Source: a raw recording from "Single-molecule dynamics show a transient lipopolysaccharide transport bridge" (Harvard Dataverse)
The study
The authors image one dye-labelled subunit at a time (LptA, B, C, D or E) in bacteria, inferred to be live Escherichia coli. The machine carries LPS from the inner to the outer membrane. Recordings at 0.1 s per frame are for tracking.

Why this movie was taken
It is one of several recordings of labelled LptB, the cytoplasmic ATPase of the inner-membrane complex, in cells with arabinose-inducible extra wild-type LptC. Here it is induced (dose unknown; the meaning of "30uL" in the file name is unsure); uninduced controls exist. Yellow to white: LptB, by TIRF (only the cell side next to the coverslip is lit). Blue: cell bodies from one phase-contrast still taken about 30 s earlier and repeated, so it cannot change and may be offset. First 150 frames of 500, 0.10 s apart, 0 to 15.2 s; no stimulus recorded. Spot-rich 30.7 µm square crop, 0.080 µm per pixel, smoothed, background subtracted, fixed contrast, no bleach or drift correction. Spots can vanish by bleaching, blinking or leaving the lit zone; some may be dye on glass. Brightness and spot counts are not comparable between movies.

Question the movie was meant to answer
How do single LptB molecules behave when extra LptC is induced, compared with uninduced cells?

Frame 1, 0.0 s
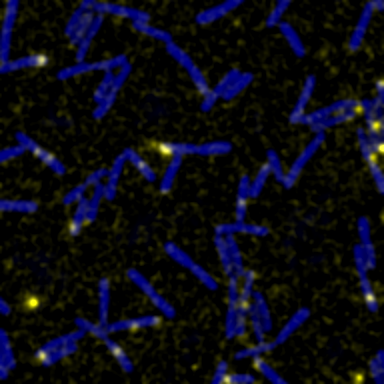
LptB is the ATPase of the LPS export machine. In work on E. coli, two copies sit under LptF and LptG in the inner membrane, and their ATP hydrolysis drives LPS out of that membrane. LptC, anchored beside LptFG, passes the LPS to LptA, which spans the periplasm to LptD-LptE in the outer membrane. A complete bridge should hold LptB nearly still, because outer-membrane proteins barely move, whereas an unbridged LptBFG or LptBFGC complex should drift within the inner membrane. LptB free in the cytoplasm would move too fast to form a sharp spot in 0.1 s.

Inducing extra LptC tests whether its supply limits bridge assembly. More LptC might complete more complexes and favour bridging, or surplus LptC might bind LptA unproductively and leave more LptB mobile.

At the start, the rod-shaped cells carry few detectable LptB molecules. Many show none, while others have one or two spots, along the body or near a pole, so detected LptB is not confined to one cell region. The sharp spots suggest slow or membrane-held LptB, but one frame cannot show whether it is bridged. The isolated bright spot away from any cell is probably dye on glass, and some spots over cells could be too.

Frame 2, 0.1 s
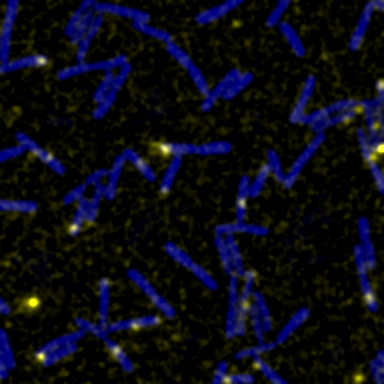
Most detected LptB molecules stay where they were over this 0.1 s, including those near cell poles and those along cell bodies. This fits LptB held in membrane complexes, since LptB free in the cytoplasm should have moved far enough to blur away.

It does not yet show bridging. A membrane complex diffusing at about 0.05 µm²/s, a plausible value for an unbridged one, would move only around 0.14 µm in one frame, less than the width of a spot. Bridged and slowly drifting LptB therefore still look alike, and only longer tracks can separate them.

A few LptB signals weaken, including one of the two in a cell at the left and some in the crowded cells at the right edge. Blinking, bleaching, movement out of the lit zone or simple noise could each explain this, so it is not evidence that complexes came apart. The extra LptC has no readable effect on this timescale.

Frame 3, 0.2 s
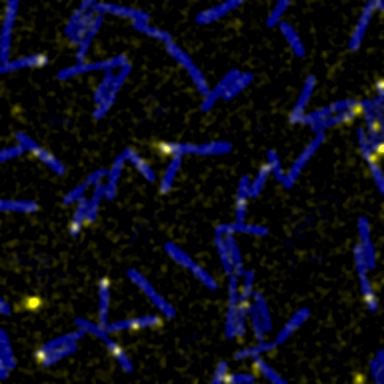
Most LptB molecules again keep their places. The clearest ones, such as the pair in neighbouring cells at the lower left (one along each cell body), shift by less than about 0.1 µm, slightly under the 0.14 µm typical step expected of an unbridged complex diffusing at 0.05 µm²/s. That leans towards slow or anchored LptB, but one short step from a few molecules cannot rule out drift, because a diffusing complex often takes small steps too.

The clearest change is at the free pole of one lower-left cell, where a faint LptB signal becomes a distinct spot without clearly changing position. This need not mean a new complex has assembled. The dye may have recovered from a blink, or LptB may have shifted slightly around the curved polar membrane, deeper into the lit zone. Signal at another pole weakens, so single-frame brightness remains a poor guide to LptB binding or release.

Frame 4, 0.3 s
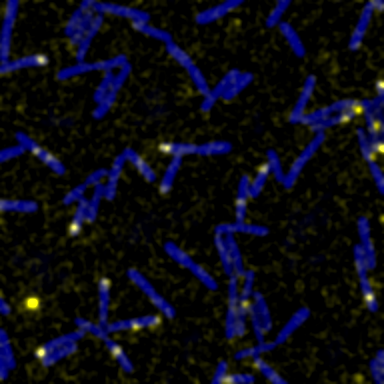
Most detected LptB molecules still hold their places, as slow or anchored membrane complexes would. The clearest pair, in the neighbouring lower-left cells, again shifts by well under 0.1 µm. An unbridged complex diffusing at 0.05 µm²/s would typically have moved about 0.2 µm over the last two intervals, so the lean towards restrained LptB strengthens a little. These are still only a few molecules, and any dye stuck to glass beneath a cell would look just as still.

LptB brightens at the pole of a cell in the left-hand cluster, while a faint neighbouring signal, at the tip of the adjacent cell, nearly disappears. A molecule is unlikely to have passed between the two: they appear to be separate cells, and the polar spot was already there. A spot near the lower right, apparently outside any cell, also dims strongly. Dye behaviour or noise can therefore cause such losses without LptB leaving a complex. No effect of extra LptC can be read yet.

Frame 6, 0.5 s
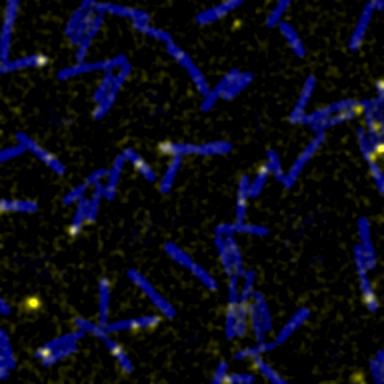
LptB now shows two kinds of behaviour side by side, which fits a mix of restrained and mobile membrane complexes. At the outer pole of the lower-left cell pair, LptB moves inward in two successive steps, about 0.35 µm over 0.2 s, dimming as it goes. An unbridged complex diffusing at 0.05 µm²/s would typically cover about 0.2 µm, so this track is compatible with drift in the inner membrane and hard to reconcile with a bridge anchored in the outer membrane. One dye bleaching as another appears nearby could mimic it.

Stage or whole-field drift does not explain the movement, because the clear pair in neighbouring cells and the isolated glass spot shift by less than 0.1 µm. LptB in the crowded lower-centre group goes from a distinct spot to a diffuse patch, perhaps by moving during the exposure, though fading would look similar. Other losses and gains remain ambiguous, and without uninduced cells none of this can be assigned to extra LptC.

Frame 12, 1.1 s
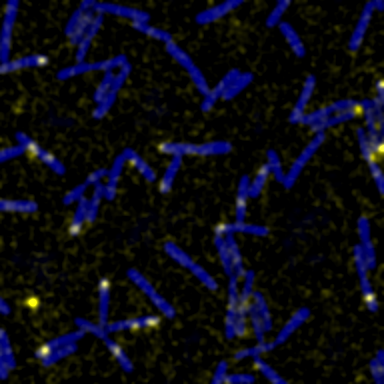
Most of the clear LptB molecules stay restrained over a span long enough to be informative. The pair in the neighbouring lower-left cells moves by about 0.1 µm or less in 0.6 s, whereas free membrane diffusion at 0.05 µm²/s would typically give about 0.35 µm. This favours bridged LptB, although adsorbed dye could look the same.

At the outer pole of the lower-left cell pair, LptB stays bright and keeps travelling. It moves a further 0.4 µm inward by 1.0 s, then about 0.2 µm back by 1.1 s. From its place at 0.0 s it has covered about 0.7 µm in 1.0 s, lit in every frame and in steps of 0.25 µm or less, against roughly 0.45 µm typical at 0.05 µm²/s. The inward drift therefore did continue, and the case for an unbridged complex strengthens, though a second dye nearby could still contribute.

LptB also appears at new places: along a cell near the left edge, and at the pole of a central cell, where it persists for the last three frames. Entry into the lit zone or blink recovery is likelier than new assembly. In the lower-centre group, LptB briefly sharpens into spots, then blurs again, so permanent fading cannot explain its earlier loss. Motion and blinking both remain possible.

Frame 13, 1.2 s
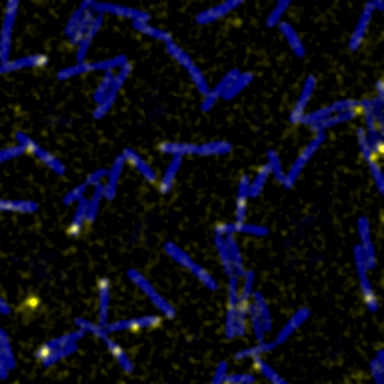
Two LptB signals in one cell of the lower-left group now behave differently, which would fit restrained and mobile complexes sharing the same membrane. The inner one, half of the clear pair I have been following, brightens but stays within about 0.1 µm, as its partner in the neighbouring cell does, so the case for restraint holds. The signal nearer the pole dims and its centre shifts about 0.3 µm poleward.

That shift is roughly twice the typical step for diffusion at 0.05 µm²/s, so one unbridged complex could make it only occasionally. The signal was already elongated at 1.1 s, so it may instead hold two close molecules, one of which blinked or bleached. If so, nothing need have moved.

In a cell toward the left edge, one of two LptB signals falls to about half while the other remains. It is still detectable in place, so a brightness fluctuation or a brief blink explains this more simply than release from the complex. No effect of extra LptC can be inferred.

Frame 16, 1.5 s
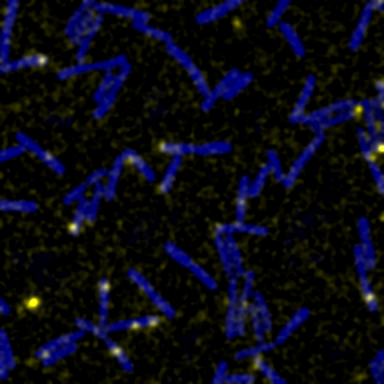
Most of the clear LptB molecules remain restrained, while others lose signal without travelling. At the outer pole of the lower-left cell pair, LptB fades over three frames but stays within about 0.15 µm. A move along the membrane does not explain that loss. Dye fading or a small shift out of the lit zone is likelier, and the steady glass spot argues against defocus.

The cell toward the left edge shows how easily motion could be misread. LptB at its junction with a neighbour disappears as LptB about 1.6 µm further along brightens, but both are visible at 1.3 s, so they are separate molecules.

In the cell with two LptB signals, the inner one dims and recovers in place, as a bridged complex with fluctuating dye would. The polar one holds for two frames, then shifts roughly 0.2–0.3 µm back inward. This reversal fits local membrane diffusion or two close, blinking molecules, not steady poleward travel.

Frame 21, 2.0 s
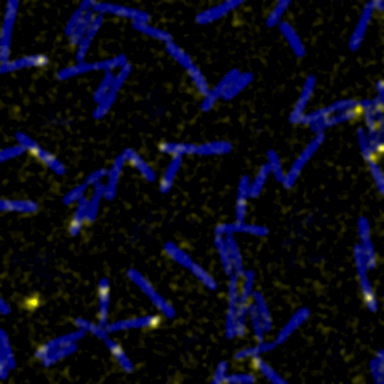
A long-held LptB molecule is lost, probably through its dye rather than by leaving its complex. The inner LptB, half of the clear pair, keeps its place to 1.6 s, is gone at 1.7 s and has not returned. Such one-step loss fits one dye bleaching or entering a long dark state. The LptB nearer the pole brightens as this happens, but a merger would require a jump of over 1 µm in 0.1 s, too fast for a membrane complex. The other half of the pair, in the neighbouring cell, still holds.

A better candidate for unbridged LptB is at the free pole in the same group, where it moves inward by about 0.4 µm from 1.7 to 2.0 s while the glass spot stays put. That is somewhat more than typical for 0.05 µm²/s, yet plausible, though two blinking molecules could mimic it.

LptB at the outer pole of the lower-left cell pair repeatedly returns and dims, so its earlier fading was reversible, not bleaching.

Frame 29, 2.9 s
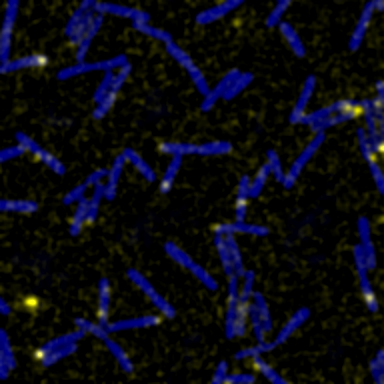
The second half of the clear LptB pair is now lost as well. It holds its place to 2.1 s, is nearly gone at 2.2 s and does not return. Loss without travel again fits bleaching or a long dark state, and does not show release from its complex.

In the upright cell of the same star-shaped group, LptB brightens near the base at 2.9 s as the polar signal weakens. A transfer is implausible: the sites are about 1.9 µm apart, and weak basal signal already flickers from 2.0 s, while polar LptB is still bright. Nor is this recovery of the inner LptB lost at 1.7 s, which sat in the neighbouring arm, so a separate molecule becoming visible is likeliest.

The polar LptB of the upright cell is not still. It shifts about 0.25 µm outward by 2.3 s, then wanders by up to roughly 0.4 µm as it dims, as an unbridged complex would, though two blinking dyes could imitate it. LptB at the pole of the neighbouring arm stays within about 0.35 µm for 0.7 s, which is what free diffusion at 0.05 µm²/s would also give, so it does not discriminate. The glass spot also fluctuates strongly, so it is useful for position but not as a brightness reference.

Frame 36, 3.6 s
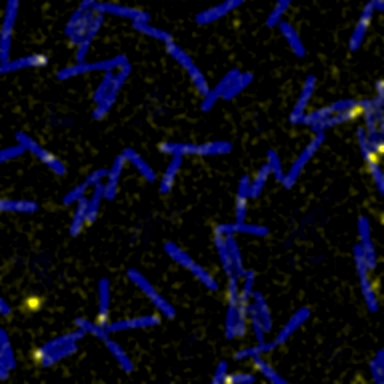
Several LptB molecules remain restrained as neighbouring signals come and go, supporting a membrane population that includes many slow or bridged complexes. Among the crowded cells at the right, LptB at two sites stays within about 0.15 µm for 0.7 s, against roughly 0.37 µm expected at 0.05 µm²/s. One brightens in place while the other loses a close companion by 3.0 s, so brightness again changes without travel. Stuck dye would also look still.

The basal LptB in the upright cell of the star-shaped group moves gradually toward the base, about 0.4 µm by 3.6 s, brightening on the way. That is a typical distance for an unbridged complex at 0.05 µm²/s, and it does not pause long enough to suggest capture into a bridge. A second dye lighting up nearby could still exaggerate the movement.

Toward the left edge, LptB seems to jump 1 µm, but both sites are visible at 3.0 s, so these are probably separate molecules. LptB at the free pole of a short central cell fades while its centre shifts about 0.3 µm, consistent with a mobile complex leaving the lit zone, or with blinking dyes.

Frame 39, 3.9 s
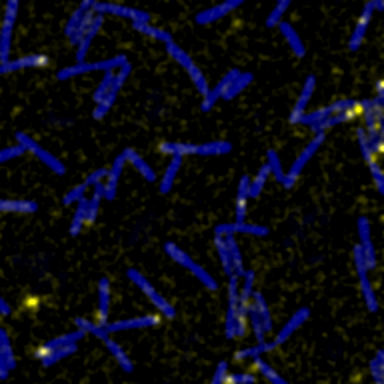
Neighbouring LptB molecules in the crowded cells at the right hold separate positions, as bridged complexes, or membrane complexes too slow to wander far in 0.3 s, would. An elongated signal there resolves into two LptB spots about 0.8 µm apart. The outer one stays within about 0.15 µm. The inner one dims and its centre shifts about 0.4 µm by 3.7 s, then recovers and holds within about 0.15 µm. A single step with blinking fits this, but overlap of the two signals probably exaggerates it.

In the same group, one LptB dims in place while another appears about 2.5 µm away at 3.7 s and stays put. They are too far apart for a transfer within the membrane, so separate dyes switching is likelier. Toward the left edge, LptB disappears in one step, again probably through its dye.

At the outer pole of the lower-left pair, LptB shifts about 0.5 µm inward, two-thirds of it in the last 0.1 s, against roughly 0.25 µm typical for 0.3 s at 0.05 µm²/s. The glass spot moves only about 0.1 µm. Local diffusion or two blinking molecules remain possible, as before.

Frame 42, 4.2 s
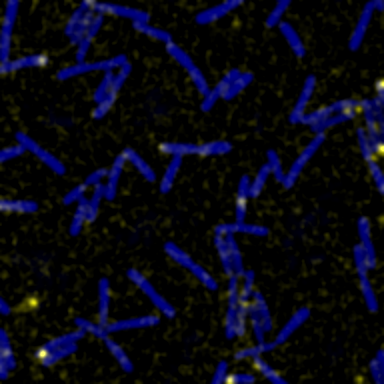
LptB signals fade where they sit, so the loss again looks like dye behaviour or exit from the lit zone rather than travel. In the star-shaped group, LptB at the pole of one arm fades in place and is gone by 4.2 s. LptB at the base of the adjoining upright cell dims, returns, then disappears, so its first loss was reversible.

At the outer pole of the lower-left pair, LptB has not continued its earlier inward shift. It drifts about 0.2 µm back outward in 0.3 s, close to the roughly 0.25 µm expected at 0.05 µm²/s. This is no hold and gives no sign of capture into a bridge. A mobile complex that reverses direction fits, as does switching between two dyes.

Among the crowded cells at the right, the outer LptB dims without moving. The inner one nearly vanishes, then reappears about 0.3 µm away, which allows either membrane diffusion or a second molecule.

The glass spot brightens, then dims and elongates with its peak nearly fixed, so it may hold several dyes. No effect of extra LptC can be read.

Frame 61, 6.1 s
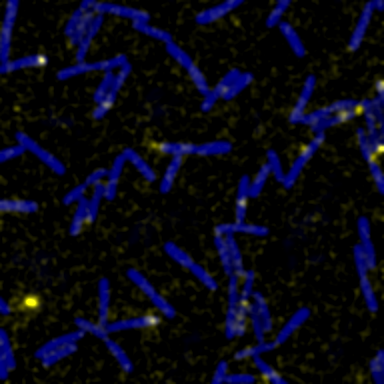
Restrained and mobile LptB now separate more clearly, as expected if bridged and unbridged complexes coexist. At the free pole of the uppermost left-hand cell, LptB stays within about 0.1 µm for 1.9 s, against roughly 0.6 µm expected at 0.05 µm²/s. This suits anchorage, though stuck dye remains possible. LptB among the crowded cells at the right also brightens in place.

In the star-shaped lower-left group, LptB near the base of the upright cell moves about 0.6 µm along it between 4.5 and 5.3 s, then fades. It is lit in every frame and advances by at most 0.23 µm at a time, which one drifting, unbridged complex explains better than switching between two fixed dyes. In an adjoining arm, LptB flickers at the pole from about 5.5 s, then shifts inward by roughly 0.5 µm by 6.1 s. Drift fits this too, although the flicker leaves room for a second molecule.

At the outer pole of the lower-left pair, LptB fades by 4.5 s and returns brightly at 5.0 s about 0.2 µm from where it dimmed. It then moves about 0.45 µm inward over 0.3 s while fading again. This fits a mobile complex with a blinking dye, or a second molecule, better than a fixed one, and shows no release. Without uninduced cells, the LptC effect remains unreadable.

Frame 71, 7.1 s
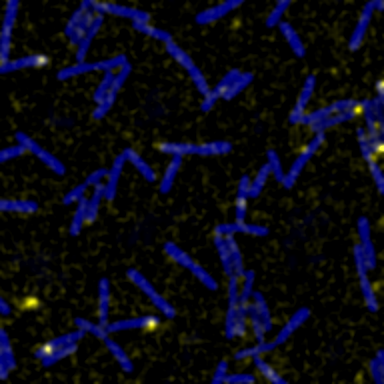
LptB again shows persistent restraint beside local movement, fitting coexisting bridged and unbridged complexes. At the free pole of the uppermost left-hand cell, LptB has now stayed within about 0.1 µm for 2.9 s, against roughly 0.8 µm expected for open membrane at 0.05 µm²/s. LptB in a central cell and at two sites among the crowded right-hand cells also holds for the full second. A small polar cap would limit displacement, but not to 0.1 µm; stuck dye remains possible.

In the star-shaped group, the polar LptB I saw shifting inward continues, about 0.45 µm further by 6.4 s. That makes 0.7 µm in 0.6 s, lit throughout, against roughly 0.35 µm typical at 0.05 µm²/s, as a mobile, unbridged complex might manage. A second LptB lights up nearer the pole by 6.4 s, so overlap could exaggerate the distance. Signal then brightens about 0.3 µm across the pole at 6.8 s and holds, more simply another molecule than a return. In the upright cell, LptB appears near the base, shifts about 0.3 µm by 6.6 s and is nearly gone by 6.9 s.

At the outer pole of the lower-left pair, LptB returns at about 6.5 s and wanders over roughly 0.5 µm, so it is mobile whether it is the same molecule or a new one.

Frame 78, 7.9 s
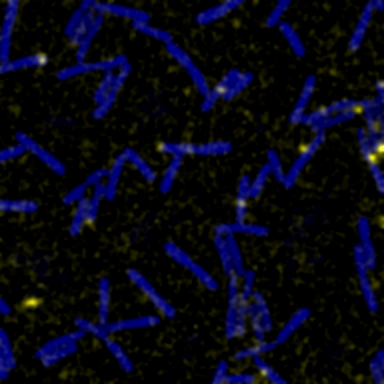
Two LptB molecules lose their signal without visible travel, again pointing to dye switching off or exit from the lit zone rather than unbinding. At the outer pole of the lower-left pair, LptB vanishes in a single frame after 7.1 s and has not returned. Its earlier returns mean a long dark state is as likely as bleaching. In the star-shaped group, polar LptB dims over about 0.2 s, its centre moving no more than about 0.2 µm, and is gone by 7.5 s.

Restraint persists elsewhere. LptB at the free pole of the uppermost left-hand cell remains within about 0.15 µm after 3.7 s, against roughly 0.9 µm for open membrane at 0.05 µm²/s. Among the crowded right-hand cells, a second LptB brightens about 1 µm from a steady one and holds, so these are separate molecules.

Near the lower centre, LptB shifts about 0.5 µm along a slanting cell by 7.6 s, then stays near its new place. Unbridged drift would typically cover about 0.3 µm in that time, so this fits, as would two blinking dyes.

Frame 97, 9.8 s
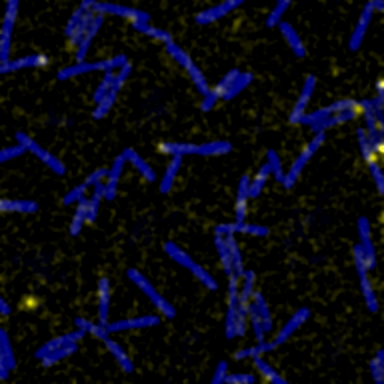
LptB again divides into long-held and locally mobile molecules, as coexisting bridged and unbridged complexes would. At the free pole of the uppermost left-hand cell, LptB has now held within about 0.15 µm for 5.6 s, against roughly 1 µm expected at 0.05 µm²/s. Stuck dye remains the main alternative to a bridge. LptB in an upright central cell also stays within about 0.2 µm for most of this interval.

A good mobile candidate lies in the stacked cells near the right edge. LptB appears there at 8.5 s and travels about 0.6 µm along the cells, mostly by 9.5 s, then dims. It is lit in every frame and no step exceeds about 0.2 µm. An unbridged complex would typically cover about 0.45 µm, and a chain of blinking dyes is now a less simple explanation.

In the crowded right-hand group, one LptB signal flares at 8.8 s and collapses by 9.2 s without changing position. LptB beside a slanting cell fades similarly. Neither change shows release from a complex.

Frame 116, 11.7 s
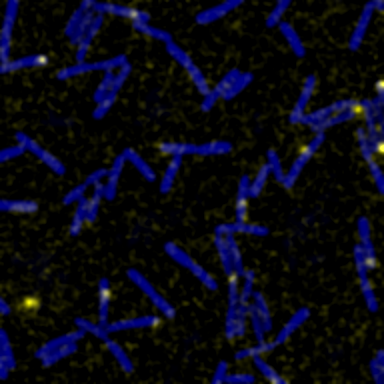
The longest-held LptB still looks anchored, as expected in a bridged complex. At the free pole of the uppermost left-hand cell it has stayed within about 0.15 µm for 7.5 s, against roughly 1.2 µm for open membrane at 0.05 µm²/s, although stuck dye remains possible.

The mobile candidate in the stacked cells near the right edge does not keep travelling. LptB there shifts another 0.2–0.3 µm at most by 10.8 s, then brightens and holds within about 0.15 µm for 0.9 s, against roughly 0.4 µm expected. Capture into a bridge could do this, but so could a second dye, so the case for sustained drift weakens.

LptB beside the slanting cell returns and flares at 11.4 s in place, so its earlier fading was reversible. One LptB in the crowded right-hand group flickers, then is gone by 11.7 s, while its neighbour holds. In the star-shaped group, LptB becomes distinct in two separate arms by 10.8 s, probably through dye recovery or entry into the lit zone rather than new assembly.

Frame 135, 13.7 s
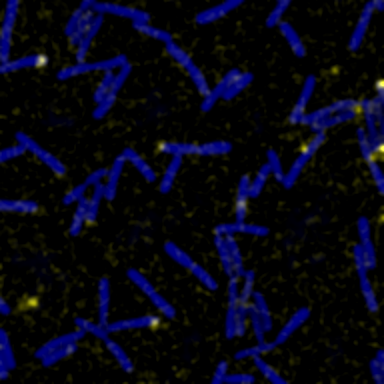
LptB goes dark and returns in the same place, as a restrained complex with a blinking dye would. In the crowded right-hand group, one LptB disappears between 12.0 and 12.3 s, then returns weakly by 13.1 s and strongly by 13.7 s, within about 0.1 µm of its old site. Open membrane at 0.05 µm²/s predicts roughly 0.6 µm. But a spot outside any cell nearby also vanishes and reappears in place, so adsorbed dye can do the same.

Restraint persists: LptB at the free pole of the uppermost left-hand cell has held within about 0.15 µm for 9.5 s, and LptB in the upright central cell within about 0.1 µm for the last 2 s.

LptB in the upright arm of the star-shaped group is gone by 12.3 s, and LptB in the stacked cells near the right edge fades from 12.2 s. The latter had held within about 0.2 µm since 10.4 s, 1.8 s in all, where open membrane predicts roughly 0.6 µm. That hold is long enough to suggest restraint, but LptB went dark briefly just before it began, so a second molecule may have taken over from the drifting one. Capture into a bridge is not established, and neither loss shows release.

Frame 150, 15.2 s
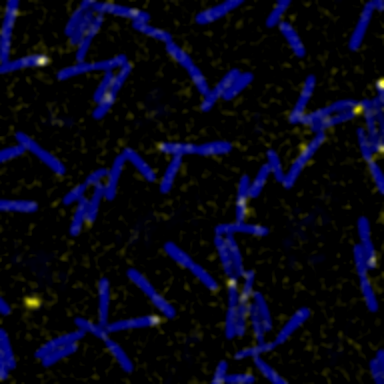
Restrained LptB molecules persist to the end of this stretch, as bridged complexes should. At the free pole of the uppermost left-hand cell, LptB has kept within about 0.1 µm of one place since 0.0 s, lit in every frame, against roughly 1.7 µm for open membrane at 0.05 µm²/s. Such unbroken signal is also what stuck or multi-dye material would give. LptB beside the slanting cell dims, and LptB at the nearby cell junction brightens, both without travelling. A spot outside any cell flares in place at 14.9 s and is gone by 15.2 s, so stuck dye still cannot be excluded.

The upright central cell now holds both kinds of LptB. The steady one stays within about 0.1 µm throughout, while a second becomes prominent about 1.1 µm further along at 14.3 s, then wanders back to about 0.5 µm away by 15.1 s. The signal stretches because two molecules are lit, and they can behave differently in one cell.

LptB also appears in the stacked cells near the right edge at 14.3 s and moves about 0.6 µm from 14.5 to 15.1 s, against roughly 0.3 µm typical at 0.05 µm²/s, as an unbridged complex might. It was probably newly lit rather than newly assembled. Whether extra LptC altered the bridged fraction needs full tracks and uninduced cells.

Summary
LptB is the ATPase that powers LPS extraction from the inner membrane. In other work, LptC and LptA link LptBFG to LptD-LptE [PMC11898776]. A complete bridge should restrain LptB, whereas an unbridged complex should drift.

Sparse LptB signals seem to include restrained and mobile ones. A clear pair in the star-shaped group holds within about 0.1 µm until each is lost in place, at 1.7 and by 2.3 s; an assumed 0.05 µm²/s predicts roughly 0.6 µm. At the free pole of the uppermost left-hand cell, LptB stays within about 0.1 µm from 0.0 to 15.2 s without a dark frame.

Other LptB travels while lit in consecutive frames: about 0.7 µm at the outer pole of the lower-left pair (0.0–1.0 s), 0.6 and 0.7 µm in the star-shaped group (4.5–5.3 and 5.8–6.4 s) and 0.6 µm in the stacked cells near the right edge (8.5–9.7 s). In the upright central cell, a mobile LptB appears beside a steady one (14.3–15.2 s). Many signals vanish in place, probably through the dyes, and some return.

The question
The movie answers only partly. LptB after LptC induction looks mixed, as if bridged and unbridged complexes coexist, but this recording alone cannot show what induction changed. Compared over 0.5 s, the median LptB track moves about 0.2 and 0.28 µm in this and a second induced recording, and about 0.23 and 0.28 µm in two uninduced ones. Recordings differ within a condition as much as between conditions, so these short samples resolve no effect of extra LptC.

I cannot estimate a bridged fraction. The longest-held signals never bleach in 15 s, as the isolated glass spot does not, so they may be stuck or multi-dye. Open-membrane predictions also exaggerate the contrast: in E. coli, TonB in the inner membrane was confined to a radius of about 0.27 µm, and the outer-membrane protein FepA to about 0.18 µm [PMC5147803]. Full-length tracks from many induced and uninduced cells are needed.

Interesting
LptB signals recur at some cell poles (0.0, 1.1, 7.1 and 15.2 s). In E. coli, new LPS is not delivered at old poles, although LptD is present there [PMC11898776]. Still polar LptB might therefore be idle bridges, stuck dye or a projection effect, while mobile polar LptB could be unbridged. Confidence in recurrence is moderate, in enrichment low. Mapping tracks onto normalised outlines and old versus new poles would test it.

LptB goes dark and returns within about 0.1 µm (12.0–13.7 s). One anchored, blinking molecule is likeliest, but different LptB molecules could successively occupy one fixed complex. Confidence in return is high, in exchange very low. Dark times in fixed cells and two-colour LptB labelling would separate these.

In the stacked cells near the right edge, LptB drifts (8.5–9.7 s), goes briefly dark, then holds within about 0.2 µm for 1.8 s (10.4–12.2 s). This could be capture into a bridge, but a second molecule could have taken over in the dark gap. Confidence is low. State-switching analysis, two-colour LptB-LptD imaging and LptA depletion, which should reduce true captures, would test it.

